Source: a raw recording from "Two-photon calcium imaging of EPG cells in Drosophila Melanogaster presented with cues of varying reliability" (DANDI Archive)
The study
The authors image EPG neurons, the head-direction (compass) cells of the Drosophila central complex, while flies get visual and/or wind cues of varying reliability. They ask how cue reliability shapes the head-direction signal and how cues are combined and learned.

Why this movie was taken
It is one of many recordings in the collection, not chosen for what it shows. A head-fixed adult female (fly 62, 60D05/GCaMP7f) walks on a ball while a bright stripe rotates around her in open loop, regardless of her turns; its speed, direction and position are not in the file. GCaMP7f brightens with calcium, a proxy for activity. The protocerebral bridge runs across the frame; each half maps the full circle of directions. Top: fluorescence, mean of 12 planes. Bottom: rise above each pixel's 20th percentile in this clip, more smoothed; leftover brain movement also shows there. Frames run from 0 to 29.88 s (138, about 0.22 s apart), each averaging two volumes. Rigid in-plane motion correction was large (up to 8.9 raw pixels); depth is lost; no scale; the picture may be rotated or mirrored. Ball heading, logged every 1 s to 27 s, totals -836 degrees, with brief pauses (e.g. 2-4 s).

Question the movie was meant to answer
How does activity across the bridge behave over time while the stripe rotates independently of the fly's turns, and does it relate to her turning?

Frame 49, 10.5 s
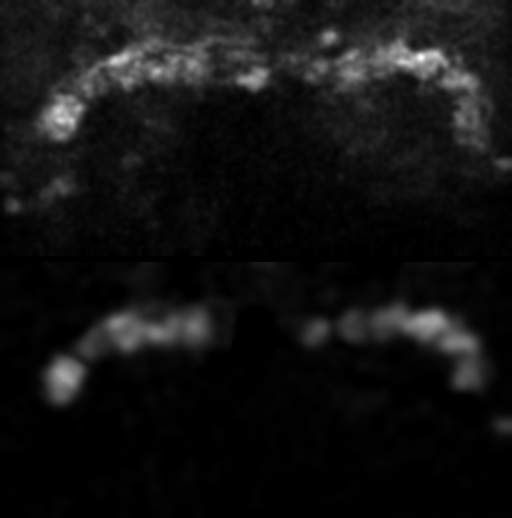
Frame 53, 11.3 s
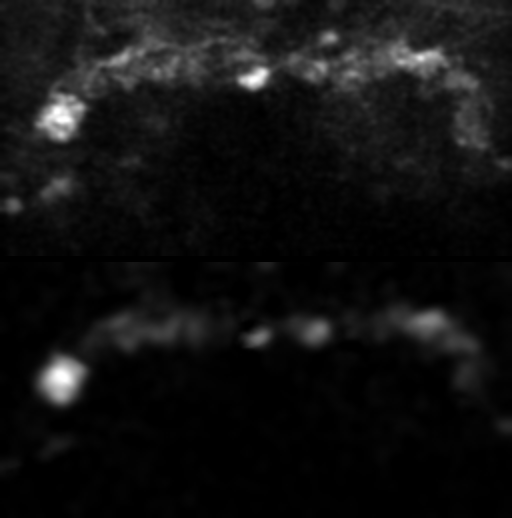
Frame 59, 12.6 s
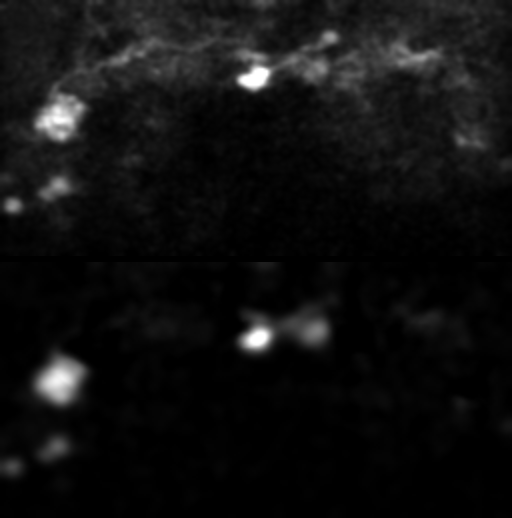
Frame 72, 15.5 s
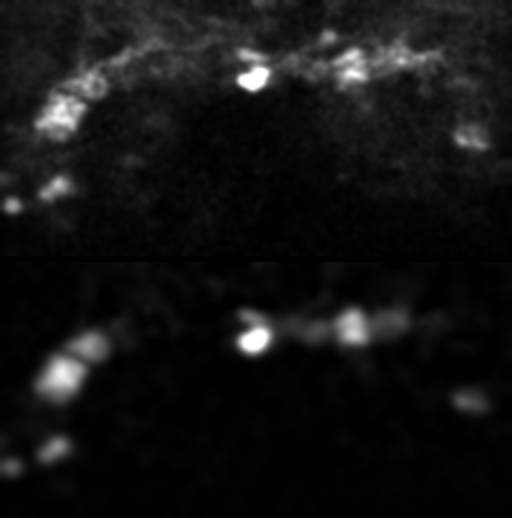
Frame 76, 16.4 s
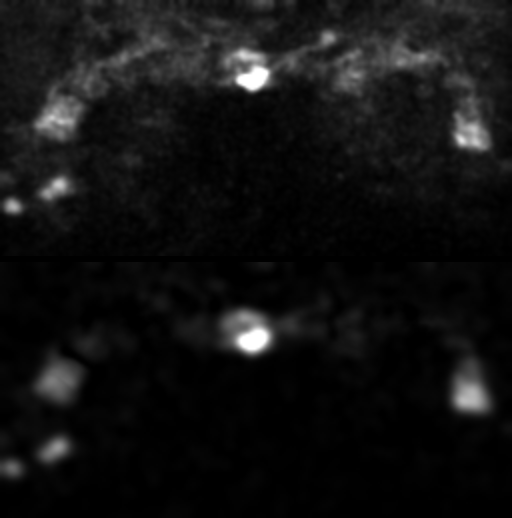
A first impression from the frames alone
Both large handovers skip the same sector of the ring and land at the same place. Frames: at 10.0-12.6 s and again at 22.2-24.4 s, mid-half activity gives way to the lateral end of half A with its near-midline partner. Both times the intervening terminals fail to peak first. They are clearly dark at 22.7 s and dim at 10.5 s. The landing site then holds for several seconds. The same terminals can be strongly active, as at 6.1 and 17.0 s, so missing label does not explain the skip. Established: ring-attractor models jump when an input is displaced far enough. Inference: if displacement alone mattered, the place could vary. A fixed place suggests that the drive is discontinuous there, for example a part of the arena where the stripe is not seen, or an uneven learned visual map that makes the lateral heading a strong anchor. Two events are few.

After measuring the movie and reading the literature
Fly compass jumps twice to one place
In one fly watching a circling stripe, the brain's compass signal twice jumped to the same distant direction about 12 s apart, which would fit one lap of a stripe at 30 degrees per second, but the stripe's position was not recorded and the fly itself turned almost one full circle between the jumps.

The stripe's position was not recorded, so what drives these jumps cannot be settled here. The jumps themselves can be checked.

EPG neurons hold a bump of activity that marks heading, driven by what the fly sees and by its own turns. A stripe that circles regardless of her turns sets the two in conflict.

Two of the three large handovers in this movie end at the same place. Near 10.4 and 22.3 s, the lateral glomerulus of half A and its near-midline partner in half B light up together, rising in about 0.4 s, while the old bump fades more slowly. At 22.7 s both bumps are bright and terminals between them are dark; the first event is less clean. The dark terminals are strongly active in an earlier sweep, so they carry label. Blurring a sweep at 30 degrees per second by calcium decay would not leave them dark, though a very fast sweep is not fully excluded. Image shift is negligible. Averaging planes is unlikely to be the cause, as both halves change together.

The third handover, at 18.1-18.8 s, lands inside the supposedly skipped sector. In four other movies the fixed skip was found in none, though two were too fast to score. In the same fly's faster movie the sector was strongly active at three of seven chosen landings.

The landings are 11.9 s apart. The paper used 30 degrees per second among its stripe speeds, a 12 s lap, and patterns 12 s apart match well soon after 10 s. If the stripe was at the same place both times, a constant offset predicts the same landing, and no special anchor is needed. I put this at about one half.

Against it, the fly herself turned about 31 degrees per second on average, and nearly a full circle between landings. The clip's 11.56 s autocorrelation peak fits her lap as well as the stripe's. Her other movie also has a slow component near her turning rate, and another fly recurs at 17 s, which fits no listed stripe speed. Matching is poor from 3 to 8 s. In favour of the stripe, the bump moved while she was still at 2.4-3.7 s, and moved both ways while she turned one way.

Why it jumps is untested. A model shows such cross-fades beyond about 90 degrees, reportedly as in experiments. A stretch where the stripe is unseen, or an uneven map, remains possible. The paper plots this kind of trial in Extended Data Fig. 7, which I could not see. What is left as new is small: two known-style jumps to one place in one fly.

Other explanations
1. Heading lap (about 15%). For: mean turning about -31 deg/s and -343 deg between landings, nearly one circle; the other fly-62 movie also has a peak near its turning rate. Against: bump moved opposite ways at 5.7-10 s and 12-15 s under same-direction turning, and moved with heading constant at 2.4-3.7 s. Two events cannot separate this from the stripe.

2. Stripe unseen behind the fly, then re-entering view (about 15% as main cause, may combine). For: a related study excluded cue positions 150-210 deg because the fly should be unable to see it. This arena covers 360 deg with one top-row panel removed on the fly's right. Against: jump of about 165-175 deg exceeds the 60 deg zone; the missing panel is only half the height of about 30 deg; no fixed skip in the same fly's faster movie. Untested without azimuth.

3. Uneven learned map with A1/B2 as anchor (about 12%, may combine). For: occupancy piles up near 330-360 deg in 2 of 2 fly-62 movies; fly 63 dwells at two zones. Against: bump drifts on from the landing; 1 of 3 large jumps lands in the skipped sector; the sector is filled at 5-10 s. ROI spacing and scaling can bias occupancy.

4. Chance match of two events (about 6%). For: n = 2, one interval; no significance test was run. Against: patterns over several seconds also match.

5. Rapid sweep blurred by calcium and two-volume averaging (about 1-2%). At 30 deg/s excluded in simulation. A sweep at about 400 deg/s with 1 s decay gave a similar vector-length ratio (0.25), but A1 rose in 1.36 s against 0.44 s; with 0.5 s decay the rise was 0.66 s and the ratio 0.36. Not fully excluded.

6. Motion, depth or label artefact (about 1%). Both halves change together and shift is at most 0.2 px; label is present.

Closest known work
Nearest opened: PMC9286743 (passages). A Drosophila ring-attractor model in which small displacements shift the bump, while beyond about 90 deg it appears at the new place before vanishing at the old, stated to match Seelig and Jayaraman 2015 and Kim et al. 2017. Same: the cross-fade. Differs: imposed stimulation at chosen places. Left as new: only that two such cross-fades recur 11.9 s apart at one ring place in one fly during a smoothly rotating cue.

PMC12321575 (opened, passages): same dataset; bump can follow visual shifts, open-loop data in Extended Data Fig. 7. No fixed-place snap in the text read.

PMC9729112 (opened, passages): open-loop bar at about 18 deg/s; times with the cue at 150-210 deg were excluded from offset analysis as invisible. A candidate cause; no recurrent jump in the passages read.

PMC5328262 (opened, passages): model of a stimulus crossing a 90 deg blind gap instantly, remapped to the full ring. This arena is 360 deg.

PMC5440168 (opened, passages): cue jumps can reset bump position.

Kim 2019 (PMC8115876), Fisher 2019 (PMC7753972), Seelig 2015 (PMC4704792): tried, not in the open collection, not read. Kim 2017 not opened, known here only through PMC9286743.

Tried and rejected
A first phase script failed on a plotting call and was rerun. Locking by mean vector was weak for the faster fly-62 movie (all at most 0.11 at listed stripe speeds), so pattern autocorrelation was used. Motion and duplicate frames rejected. Blurred sweep at stripe speed rejected by simulation. A 2x time-base error was considered: it would imply about 15 and 45 deg/s, not on the paper's list, so rejected by inference. Not run: regression of bump speed on turning, a chance test for the interval, an ROI-spacing control for occupancy. Landing phase across the two fly-62 movies cannot be compared without starting azimuth and direction. Searches in checks gave no direct report of this recurrent jump in titles or openings. The closed-loop movie rec_15981908 was not opened.

